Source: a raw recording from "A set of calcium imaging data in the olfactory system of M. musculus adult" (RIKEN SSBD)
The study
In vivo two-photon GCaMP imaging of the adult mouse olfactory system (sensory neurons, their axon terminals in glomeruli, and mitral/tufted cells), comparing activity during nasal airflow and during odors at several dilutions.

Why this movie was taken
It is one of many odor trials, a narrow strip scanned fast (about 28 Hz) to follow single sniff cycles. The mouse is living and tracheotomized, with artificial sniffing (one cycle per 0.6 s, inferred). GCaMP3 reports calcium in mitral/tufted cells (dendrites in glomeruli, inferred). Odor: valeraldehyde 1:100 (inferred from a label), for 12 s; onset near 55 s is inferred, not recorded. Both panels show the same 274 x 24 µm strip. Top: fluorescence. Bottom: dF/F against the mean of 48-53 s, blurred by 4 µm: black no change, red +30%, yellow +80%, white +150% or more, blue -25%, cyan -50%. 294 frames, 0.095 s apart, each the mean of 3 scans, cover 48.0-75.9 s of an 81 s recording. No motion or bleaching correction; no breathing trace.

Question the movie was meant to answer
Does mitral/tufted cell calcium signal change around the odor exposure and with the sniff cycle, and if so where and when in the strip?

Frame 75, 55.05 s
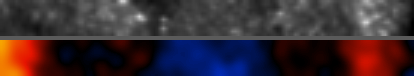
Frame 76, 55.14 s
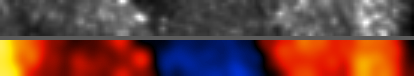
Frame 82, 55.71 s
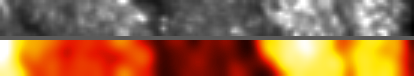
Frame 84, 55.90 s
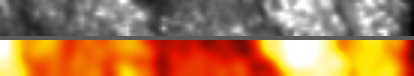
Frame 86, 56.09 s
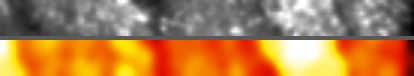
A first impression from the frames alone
One dendritic region answers odor first, falls almost silent during odor, then responds again after odor loss. Seen: the near end is the first region to rise (about 54.95 s) and the most fully adapted by about 61-62 s. It stays near its mean until about 67.5 s, then rises again while the far glomeruli lose their drive. The kymograph shows two active epochs with a quiet one between. Known: strongly driven sensory neurons can fire a short burst and then fall silent through desensitization or depolarization block. Inference: a very sensitive receptor would explain the early onset, the silence at full concentration and the return as residual odor thins. Release from lateral inhibition is the main rival, because the return begins as the far glomeruli switch off. Earlier notes report the same sequence in three other trials.

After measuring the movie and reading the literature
Smell region fires, fades, returns after odor
In all four repeat trials opened from one field of view, the left edge of a strip of mouse smell-processing tissue lit up first when the odor started, faded to a weak signal within about six seconds, and lit up again in sniff-by-sniff pulses after the odor ended; why it returns was not tested.

The sequence is real in 4 of 4 trials of one field, presumably one mouse. The cause is untested: no blank, dilution series, odor trace, axon imaging or block of inhibition was available.

What is seen. About 10-12 um of tissue at the near edge, clipped by the frame, reaches 25% of its peak at 54.99 s, against 55.06-55.13 s for the far glomeruli; the order holds in 4 of 4 by this measure. The lead over far2 is below one frame, adjacent tissue ties, and a fixed threshold gives 3 of 4. The signal peaks at dF/F 1.32 and falls to 0.115 by 66-67 s. "Almost silent" is slightly too strong: it stays 5-8 baseline SD above pre-odor. At 67.4-67.9 s, 0.2-0.6 s after far1 has half fallen, it returns and builds over seconds in sniff-locked pulses, at least 13-fold larger than before odor in 4 of 4.

Could processing create it? Three-scan averaging, the short excerpt and blurring limit timing and hide the return's end; the dim baseline inflates dF/F. None makes two separate epochs: the gray panel shows them too, as does subtraction of neighboring haze, and window shifts do not reproduce the return. Landmark structure departs from baseline during odor and recovers after it, so an axial shift might deepen the quiet period but cannot explain the return.

What is inferred. A sensitive channel, muted by strong odor and driven again by residual odor or recovering input, fits the slow sniff-locked return. Depolarization block is only one option; in one study controls kept firing where OMP-lacking neurons fell silent. The nearest published work found complex ON/OFF dynamics in output but not in sensory input, which leans against a peripheral cause.

Release from inhibition is the main rival. In trial _1 far2 switches off during odor and near does not rebound. This is one event and counts only against far2; far1 and unseen glomeruli remain possible.

Other results against a special region: G2 also gains sniff modulation after odor and shares its late phase; a clear later fall occurs in only 2 of 4 trials; near-far2 anticorrelation holds in 1 of 4; the peak-return pattern match is weaker in _1 (0.81).

In print, ON-plus-OFF mitral/tufted glomeruli are known (28 of 500, PMC8474650), as are seconds-long post-odor patterns and non-monotonic sensitive glomeruli. What is left is the near-mute period followed by a growing, sniff-locked return. The probable source could not be opened. I rate this a new case of a known kind.

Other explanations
1) Release from lateral inhibition (about 25-30%). For: return starts 0.2-0.6 s after far1 falls, 4 of 4. Against: in the 1 trial of 4 where far2 switches off during odor (_1: 0.41 at 57-58 s to -0.17 at 60-61 s) near keeps falling (0.65 to 0.17, then 0.06). One event, and it speaks only against far2 as the brake; far1 stayed on, and far1, unseen glomeruli or slowly decaying global inhibition are not excluded. Any offset-locked event coincides with far1 loss.
2) Mitral/tufted rebound (OFF response) without residual odor (about 10%). For: OFF responses are documented (PMC13066794, PMC8474650). Against: 8 s of strong sniff locking needs sniff-driven input; yet rebound could amplify the airflow input, which is near zero here before odor.
3) Contaminated line or valve/airflow change after offset: needs a blank, untested. Contaminated line is a form of residual odor; a changed airflow is a separate possibility.
4) Motion or focus as cause of the return (under 5%): window shifts do not reproduce it, and post-odor structure matches baseline at r 0.86-0.96. As a contributor to the quiet period: not excluded.

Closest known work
PMC8474650 (opened), Storace & Cohen 2021: nearest. 28/500 mitral/tufted glomerular measurements had both an ON and an OFF response, in a set of complex dynamics not seen in sensory input. Same: ON plus OFF in one glomerulus. Different, and all that is left as new: a near-mute period during 12 s of odor, then a sniff-locked return growing over seconds. It leans against a purely peripheral origin, i.e. against the first reader's mechanism.
PMC13066794 (opened), 2026: mouse mitral/tufted ON and OFF patterns anticorrelated for seconds; release of inhibition suggested. Same: some regions active after odor while ON regions are suppressed. Different: this region is both ON and OFF.
PMC11908152 (opened): nearly half of mitral/tufted glomeruli rise then fall with concentration, more so if sensitive; model needs interglomerular inhibition. Same: predicts a return at lower concentration. Different: separate concentrations; their drop is not rapid adaptation.
PMC8059884 (opened): glutamate input can become highly adapting as concentration rises. No return described in passages read.
PMC7198493 (opened): silencing after a burst in sensory neurons lacking OMP; controls kept firing. Weakens depolarization block as a default.
PMC3578271 (opened): OFF responses in juxtaglomerular cells.
PMC4672005 (opened): passages read did not cover offset.
Lecoq 2009 (PMC6666444), Reisert & Matthews 1999 (PMC2269541): not available.

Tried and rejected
Lateral drift; saturation or clipping; duplicated frames; haze from neighboring tissue. far2 as the brake: one contrary event, trial _1. Anticorrelation of near with far2 after odor: r = -0.82 in _5 but 0.19, 0.54, 0.53 in _4, _3, _1, not general. Late sniff phase as unique to near: rejected, G2 shares it. The phase reference was checked against 'mid': with a 0.6 s cycle it moves 4, 1 and -4 ms between pre- and post-odor in three trials but 58 ms in _1. Near's sniff phase during odor was too weak to interpret. Gray-panel dF/F (peak about 6) was discarded as an offset effect.

